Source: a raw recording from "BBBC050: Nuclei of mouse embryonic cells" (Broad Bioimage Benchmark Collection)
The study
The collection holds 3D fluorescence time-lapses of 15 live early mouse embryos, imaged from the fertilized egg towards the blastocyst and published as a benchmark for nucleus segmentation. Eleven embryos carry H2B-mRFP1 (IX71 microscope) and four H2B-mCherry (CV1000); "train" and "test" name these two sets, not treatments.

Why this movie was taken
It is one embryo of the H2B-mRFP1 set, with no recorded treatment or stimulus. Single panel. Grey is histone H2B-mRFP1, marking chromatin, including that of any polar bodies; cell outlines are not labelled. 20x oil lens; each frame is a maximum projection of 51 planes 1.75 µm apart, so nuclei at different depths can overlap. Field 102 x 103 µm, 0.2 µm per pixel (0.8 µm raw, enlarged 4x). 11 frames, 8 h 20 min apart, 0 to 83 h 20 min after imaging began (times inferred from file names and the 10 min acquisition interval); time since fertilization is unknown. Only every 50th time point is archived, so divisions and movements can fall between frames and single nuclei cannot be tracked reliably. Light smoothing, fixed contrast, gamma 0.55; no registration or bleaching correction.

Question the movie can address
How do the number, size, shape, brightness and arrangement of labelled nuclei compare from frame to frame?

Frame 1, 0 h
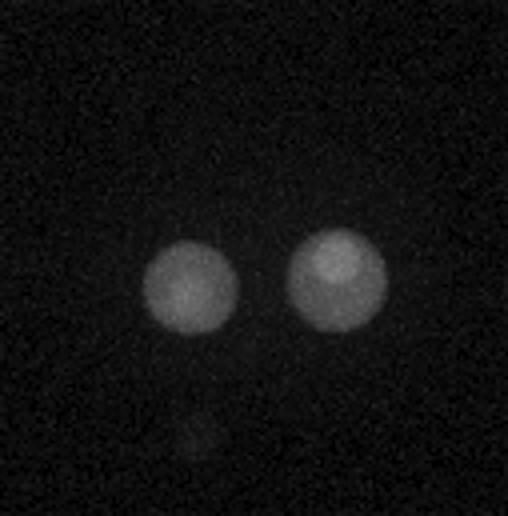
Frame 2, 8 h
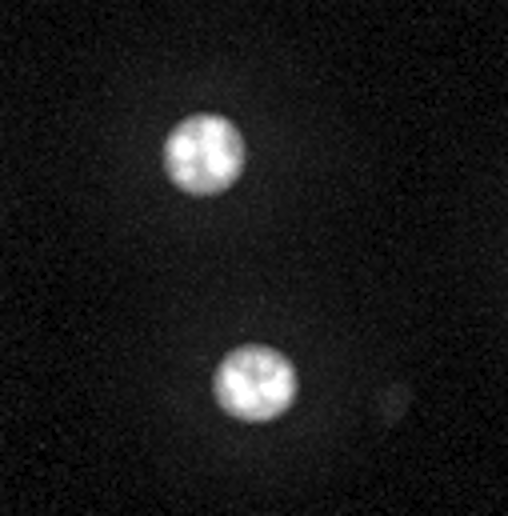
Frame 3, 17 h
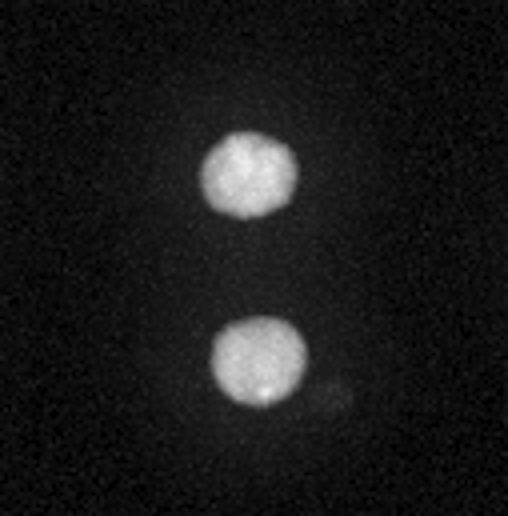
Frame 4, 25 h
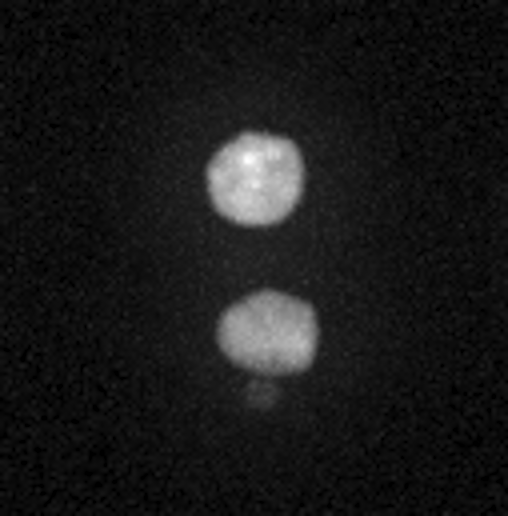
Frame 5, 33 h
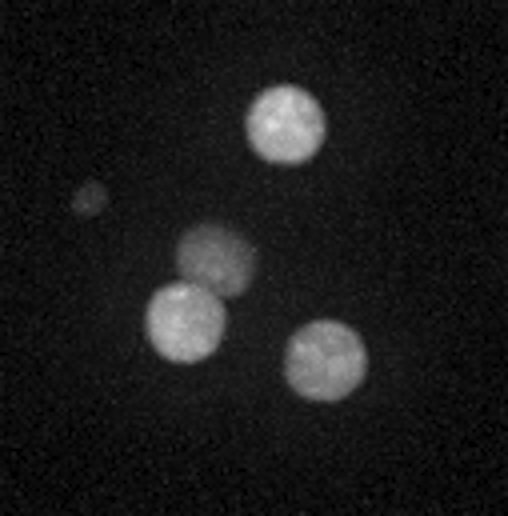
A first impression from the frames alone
The H2B-rich disc lies in the larger pronucleus, the one farther from the presumed polar body. Seen: the larger pronucleus holds a filled disc about 10 µm wide, clearly brighter than its nucleoplasm; the smaller one has none. In projection the faint polar-body-like patch lies about 30 µm from the smaller pronucleus and about 42 µm from the larger. Known: in mouse the maternal pronucleus is usually the smaller and forms near the second polar body. Inference: the disc is probably in the paternal pronucleus, so labelled histone may accumulate in or on its nucleolus precursor body in a parent-specific way. The notes used size alone; polar-body proximity is a second, weak cue. A filled histone-rich disc is unexpected, since nucleolus precursor bodies are usually poor in DNA.

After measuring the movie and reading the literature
One pronucleus carries a bright histone-rich ball
In all four mouse zygotes examined, the larger of the two parental nuclei, probably the sperm-derived one, holds a sharp disc about 9 µm wide with nearly twice the tagged-histone brightness of its surroundings, while the smaller nucleus has only a weaker or smaller bright area.

A mouse zygote carries its parents' genomes in two pronuclei, each usually with one large, silent nucleolus precursor body (NPB). Chromatin is known to ring this body, so a histone label might be expected to outline it or leave it dark. In these embryos one pronucleus instead carries a bright disc.

Untested first: there is no NPB marker, parental mark, z-stack or untagged histone stain here. What the disc is, whose pronucleus holds it, and why, are inferences.

Seen: in 4 of 4 embryos the larger pronucleus holds a sharp disc of 8.5-8.6 µm at 1.92-1.99 times its surroundings. Three of these are movies the reader did not have. In 3 of 3 embryos with a visible polar-body-like patch, the disc is in the pronucleus farther from it: 41.7 against 29.6 µm, 51.7 against 31.2, 46.1 against 30.9. The ranking does not depend on the display scaling.

Against the reader: the smaller pronucleus is not empty. Its best contrast at 4.5 µm radius is 1.28-1.56, against 1.90-1.93 in the larger and 1.16-1.31 in later nuclei. In Emb06 it matches a smaller, 5 µm body of equal concentration; in the other three it looks more like a broad, weaker area. The difference is thus one of degree, and in one embryo perhaps only of NPB size.

Could the projection have made it? It cannot place a same-size disc in the larger nucleus four times, and a uniform nucleus gives at most 1.13 in simulation. It can, however, make a thick coat look like a ball. Three embryos have flat tops and exclude a thin hollow shell; Emb08 has a 10% central dip that fits a coat.

Identity: published total NPB volume is about 600-620 µm3 per zygote; an equal split is about 8.4 µm each, matching the disc. Parent: experimenters take the larger pronucleus farthest from the second polar body as male. Size and parent coincide here, and 4 of 4 is only p = 0.06. Parent-specific accumulation is therefore only partly supported.

The nearest paper I opened reports overexpressed H2B in the nucleoli of cultured cells; here the label also came from injected mRNA, so surplus tagged protein may explain the brightness. What is left as new is the difference between the two pronuclei. I did not find it in print, but the figures and movies of zygote papers with tagged H2B were not viewable. The raw stacks of all 15 embryos would settle frequency and shell against ball; an NPB marker and size-reversed zygotes would settle identity and parent.

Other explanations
1. The smaller pronucleus has a smaller or split NPB with the same H2B concentration (about 45% as a main contributor). For: Emb06's small pronucleus (1.42, 1.33, 1.28 at radii 2.5, 3.5, 4.5 µm) is matched by a simulated 5 µm ball of equal concentration (1.42, 1.33, 1.28). Against: in the other 3 of 4, contrast rises with radius (to 1.44-1.56), nearer a broad, weaker area, as in the simulated 8.6 µm ball of lower contrast (1.19, 1.30, 1.35), though not an exact match.
2. Perinucleolar chromatin coat seen as a disc in maximum projection (about 35%). For: heterochromatin rings around NPBs are established (PMC7348780); thick coats fit. Against: no strong rim in 3/4. It would still leave the difference between pronuclei.
3. Pronuclear size rather than parent sets the accumulation (about 35%): not separable, since size and polar-body cues agree in all three embryos with both.
4. Tagged-protein overexpression (about 60% that native H2B would look different): label came from microinjected mRNA; dose not found.
5. Object above or below the nucleus (under 3%): same-size disc within the larger pronucleus 4/4.
6. Clipping, noise, display scaling (under 3%): no clipping in the main frame; ranking survives rescaling; simulated uniform nucleus at most 1.13.
Not mutually exclusive.

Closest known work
NEAREST: PMC6165600 (opened, passages): overexpressed H2B-ECFP enters nucleoli in about 40% of cultured cancer cells. Same: tagged H2B in nucleoli. Differs: somatic, no parental comparison. LEFT AS NEW: the consistent difference between the two pronuclei of a zygote, 4/4, if figures I could not see do not already show it.
PMC6101414 (opened, passages): NPB number and volume in mouse zygotes, H2B-mCherry as chromosome label. Same: NPB size. Differs: no male/female H2B difference in the passages read; its movies could show one.
PMC5440048 (opened, passages): eGFP-H2B mRNA in zygotes, nucleoli marked in Fig. 1; whether bright or dark was not visible to me.
PMC9283401 (opened, passages): male/female eGFP-H2B mobility and the size and polar-body rule; no nucleolar result by keyword. It reports almost no excess unbound eGFP-H2B at its dose, which counts mildly against a surplus pool if the dose here was similar.
PMC7348780 (opened, passages): perinucleolar heterochromatin rings in both pronuclei, by DAPI.
PMC11065130 (opened, passages): review; NPM2 targeted to the nucleolus.
PMC7864974 (opened, passages): live pronuclei with H2B-mCherry; no nucleolar finding by keyword.
PMC5738438, PMC4997359 (abstracts only): nucleoplasmin stores H2A-H2B, a possible, untested link.

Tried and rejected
Half-height segmentation of small pronuclei gave blobs of 4.8-7.3 µm, solidity 0.80-0.95, so they were not treated as true discs. A first noise-free simulation made shells look easy to reject; with 0.8 µm raw pixels and noise the rim is much weaker, so the claim of a filled ball was lowered. The simulated texture (0.04-0.06) is below the measured (0.08-0.17), so its uniform null is optimistic. A 4-sigma test failed to find the visible frame-1 patches, so it is not counted as negative. Small candidates of 4.6 µm in Emb08 and 5.6 µm in Emb06 were rejected as noise-sized. A fifth movie could not be opened. Ten searches found no report of the asymmetry.

